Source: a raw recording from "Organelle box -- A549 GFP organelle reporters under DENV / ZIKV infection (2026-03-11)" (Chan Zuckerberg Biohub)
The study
Live A549 human lung adenocarcinoma cells, each well carrying one GFP-tagged organelle marker, were imaged in 3D every 6 h on a spinning-disk confocal, uninfected or infected with Dengue or Zika virus. The collection allows organelle reporters to be compared across these conditions.

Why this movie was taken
It is one uninfected control field (well A5) among 17 control fields (wells A5 and B5) for this marker, alongside 9 Dengue and 9 Zika fields; it was not picked for what it shows and may be uneventful. Left panel: GFP-tagged EDC4, a marker for P-bodies, in grey. Right panel: label-free phase of the same field, one plane. There are only 4 frames, at 0, 6, 12 and 18 h after the first frame; 0.353 µm per pixel. GFP is a maximum projection that may not span the full cell depth, shown at gamma 0.7 with fixed contrast, and the brightest parts can saturate. Bleaching, drift and focus are not corrected. Cells can move, divide or detach unseen between frames. Machine-predicted nucleus and membrane channels are not shown. Fields of one well may overlap.

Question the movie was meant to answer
Without virus, how is the EDC4 signal distributed within and between cells, and do it, cell shape or cell number change over 18 h?

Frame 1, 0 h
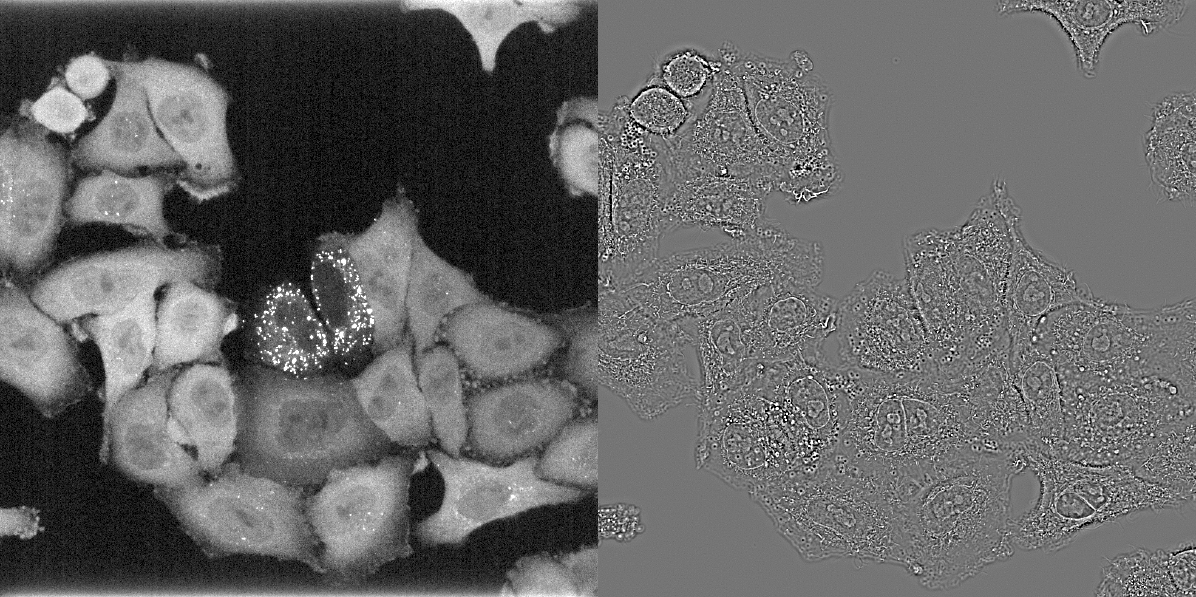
EDC4 is a large scaffold protein that, in other work, gathers the decapping enzyme DCP2, its regulators and the exonuclease XRN1 (PMC13103063). It helps build P-bodies, cytoplasmic condensates of protein and untranslated mRNA that exchange material with the surrounding cytosol. Flaviviruses can disturb these granules, so this uninfected field tests how much they, and the A549 cells themselves, vary over 18 h without virus.

At the start, the cells form spread epithelial islands with open substrate around them, leaving room to migrate and divide. The reporter is strikingly uneven between cells. Two adjacent cells pack it into roughly 80 to 110 bright puncta each around their nuclei, over a cytoplasm dimmer than most neighbours'. The puncta hold at least a third of their signal; saturation hides the full share. They may be sisters sharing an inherited state, but no division was seen. Most other cells keep the signal diffuse, with few or no small puncta. Since U2OS cells average about 4 to 7 P-bodies when EDC4 is stained (PMC3534667), these may not be short of P-bodies, and the punctate pair may be the unusual ones. The diffuse cells could instead carry tag that is cleaved or poorly incorporated; GFP alone cannot decide. Nuclei are only slightly dimmer than cytoplasm, which could reflect cytoplasm projected over them or small GFP fragments entering.

Two rounded, bright cells at the edge of the upper island could be mitotic, newly divided or detaching; their thickness probably adds to their brightness.

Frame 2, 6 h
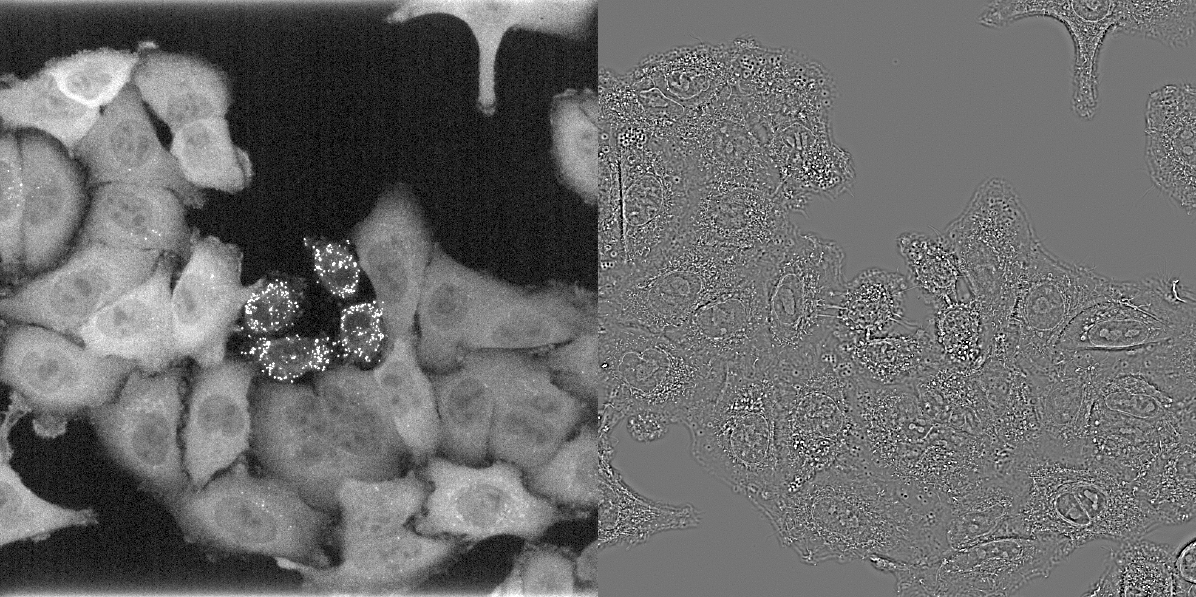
The two P-body-rich cells have most likely each divided: four smaller cells now occupy their place, each with dozens of bright EDC4 puncta around its nucleus and dim cytoplasm between them. Thin retraction fibres strung from some of them fit recent rounding or retraction. Two such cells migrating in is less likely, since none were visible nearby. That both apparently divided within the same 6 h fits the idea that they were sisters, without proving it. The group's puncta rose only from about 190 to 240, so each cell now holds roughly 60 where each founder held almost 100. In other work P-bodies dissolve before mitosis and reassemble late in cytokinesis, and daughters keep no memory of the mother's P-body number (PMC3534667). These daughters therefore probably rebuilt their puncta, although intact granules could have been shared out. Either way, the punctate state is present in all four cells while their neighbours keep EDC4 mostly diffuse, pointing to a heritable difference in the reporter or in P-body assembly rather than a brief stress response.

In the diffuse cells, the sparse small puncta have become fewer for the cell area, about two thirds of the starting density.

The rounded cells at the upper island's edge are gone, and flattened cells lie there now. This favours respreading after mitosis over detachment, though the switch was not seen. Nearby cells have also spread, closing gaps within the island.

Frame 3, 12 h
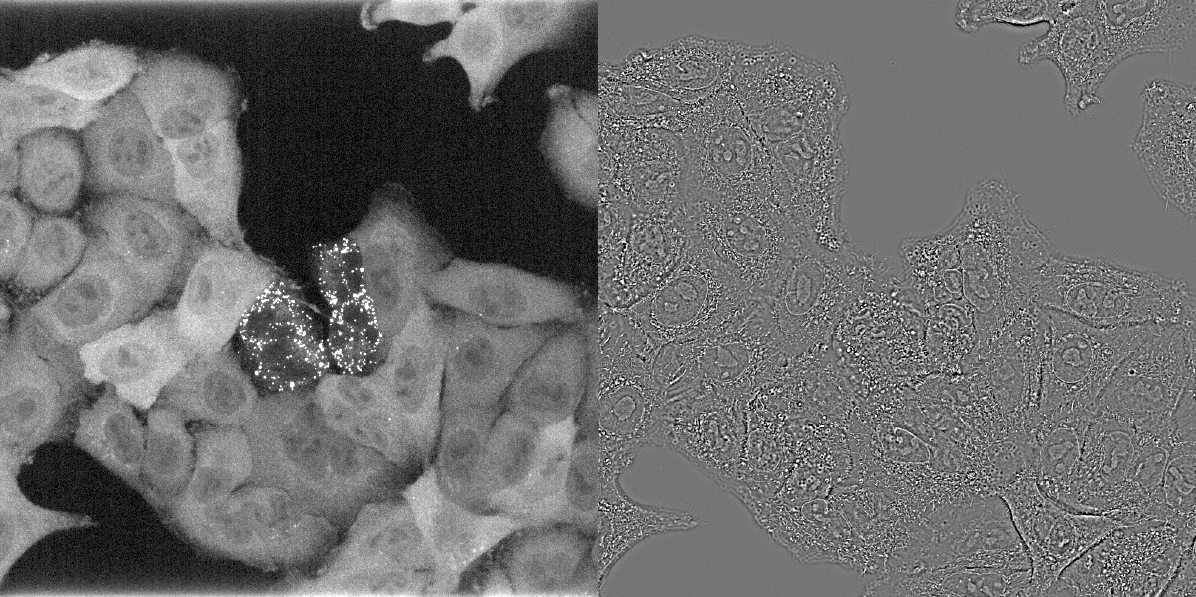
The P-body-rich group keeps its condensed EDC4 while drawing together. The left pair has closed the gap between its cells and forms one broad patch, with puncta scattered through most of it but sparse in a dim outer rim. The area its puncta occupy has grown only modestly, by roughly 15% over the two separate cells, so contact contributes as much as flattening. No border is resolved inside this patch. In the upper right-hand cell, phase outlines at least two small rounded nuclei or nuclear lobes side by side, matching puncta-free areas in EDC4. The recent division may thus have left lobed or multiple nuclei, although overlapping cells could look similar. No neighbour has gained comparable puncta. A state that persists this long within one group supports an inherited difference over a transient or spreading signal.

In the diffuse cells, small puncta have thinned further, to about a third of their starting density. Fewer or smaller P-bodies would do this, but so would slight bleaching or a focus change, so the cause is open.

Proliferation probably continues in diffuse cells too. A large cell near the left edge has been replaced by two smaller adjacent ones, and more small cells crowd beside the lower gap, although migration could contribute there. Their EDC4 remains diffuse, so division need not shift cells into the punctate state. The island has also closed open substrate along its lower side by spreading, with added cells probably helping.

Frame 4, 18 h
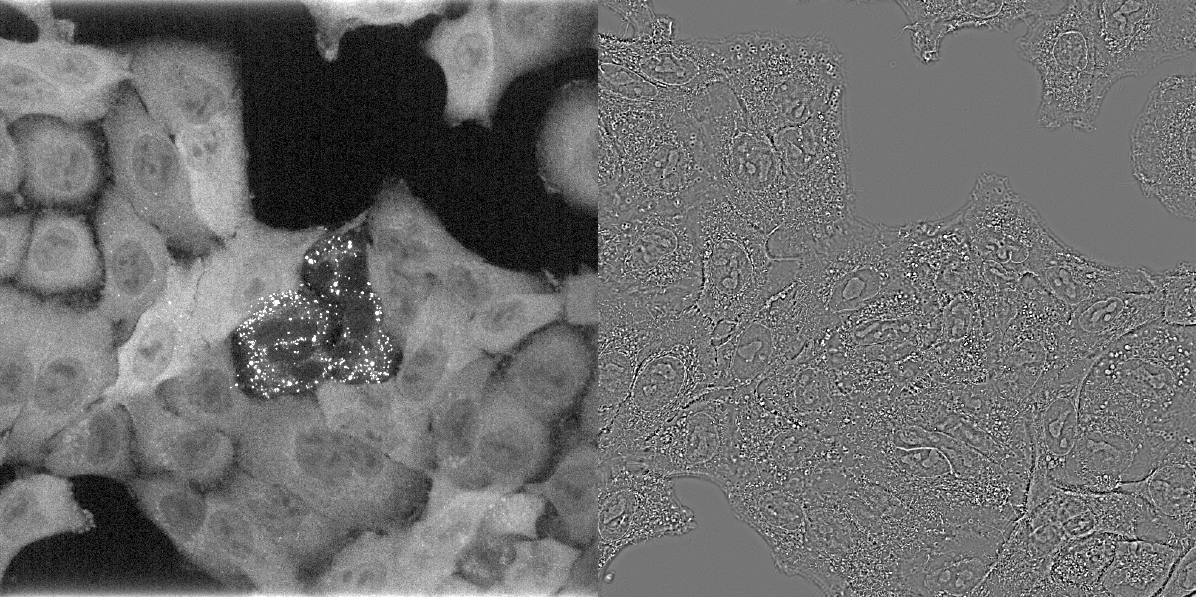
The P-body-rich group holds its condensed EDC4 state to the end. Its cells keep dozens of bright puncta in dim cytoplasm, while directly touching neighbours stay diffuse with at most sparse, small puncta. Contact, crowding and another 6 h have not spread the state, further supporting a stable, cell-intrinsic difference. The cells have flattened clearly in this interval: the puncta now cover about a quarter to a third more area in both pairs, with little change in total number, as expected if thinning cytoplasm carries granules outward. In the left pair, puncta surround three dark areas that phase also outlines as nuclei or nuclear lobes, two elongated and one smaller, and line the narrow strip between the long ones, as expected for cytoplasmic granules excluded from nuclei. Two daughters would normally show two nuclei, so at least one cell may be binucleate or have a lobed nucleus; no border is resolved there.

The epithelium meanwhile keeps rearranging. The right-hand punctate cells now abut the left pair, and a diffuse neighbour has spread along the open edge, helping close the notch; another has stretched into a long, thin shape. The lower gap has narrowed too, probably through actin-driven spreading. Small puncta in diffuse cells stay sparse and do not drop further. Without virus, then, cell shape and packing change considerably, while the EDC4 pattern differs between cells far more than it changes over time.

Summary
EDC4 is a decapping scaffold that, in other work, helps gather untranslated mRNA and decay enzymes into P-bodies, condensates that exchange material with the cytosol. These uninfected A549 cells formed a spreading epithelial island with two distinct reporter states. At 0 h, two adjacent cells held almost 100 bright EDC4 puncta each in dim cytoplasm, while the others kept the signal mostly diffuse, with sparse small puncta at most. By 6 h, four smaller punctate cells occupied the pair's place, with roughly 60 puncta each, most likely after both had divided, although no mitosis was caught. By 12 h they were drawing together, and by 18 h they had flattened, carrying puncta outward, and were closely packed and still punctate. The diffuse cells also rearranged: rounded cells at the island's edge were replaced by flattened ones by 6 h, probably after mitosis. Open substrate fell from about 40% to 20% of the field by 18 h, probably through spreading, migration and division.

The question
The movie answers the question partly. All four frames show EDC4 varying sharply between cells: one small group is strongly punctate and most cells are diffuse. Within punctate cells, granules cluster around the nuclei at 0 and 6 h and occupy a wider area by 18 h, as the cells spread. No neighbour visibly acquired comparable puncta; the sparse small puncta of diffuse cells instead thinned to about a third of their starting density by 12 h and stayed low. The same early thinning appears to varying degrees in three other control fields, so it is not peculiar to this island, but bleaching or focus could contribute. Cell shape and packing changed throughout. Cell number probably rose, most clearly from two to four punctate cells between 0 and 6 h, but cells crossing the field edges prevent a net count. Six-hour gaps hide mitotic P-body dynamics. Two of the three other control fields examined, both from the other well, also contain one strongly punctate group each that stays punctate for 18 h, so the state recurs, but its frequency is not known.

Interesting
1. The punctate state apparently passed through division without spreading to touching neighbours. In other work P-body numbers are not remembered from mother to daughter (PMC3534667), which makes a distinct reporter integration somewhat more likely than inherited P-body regulation; I am fairly confident the state is stable, but not of its cause. Sorting and cloning both states, then staining endogenous EDC4 and DCP1A, would separate these.

2. Diffuse cells have appreciable GFP over their nuclei, with darker nucleolus-like spots, whereas punctate cells' nuclei are dark. Diffuse cells may therefore contain small GFP fragments rather than intact EDC4 fusion. This is a moderate-confidence guess, since projected cytoplasm contributes. Anti-GFP blots of sorted cells and single optical sections would test it.

3. Some cells may have multiple or lobed nuclei. A large, dim, diffuse cell below the punctate group shows two closely apposed nuclei at 0 h; at 6 h they sit apart beneath a cleft in its upper margin, and at 12 and 18 h a lobed pair is pressed together again. The left punctate pair shows three nucleus-like areas at 18 h. Failed or uneven cytokinesis is one explanation; confidence is moderate because tightly apposed cells could look similar. Membrane and DNA labels with imaging every 10 minutes would decide, and show whether such cells divide again.

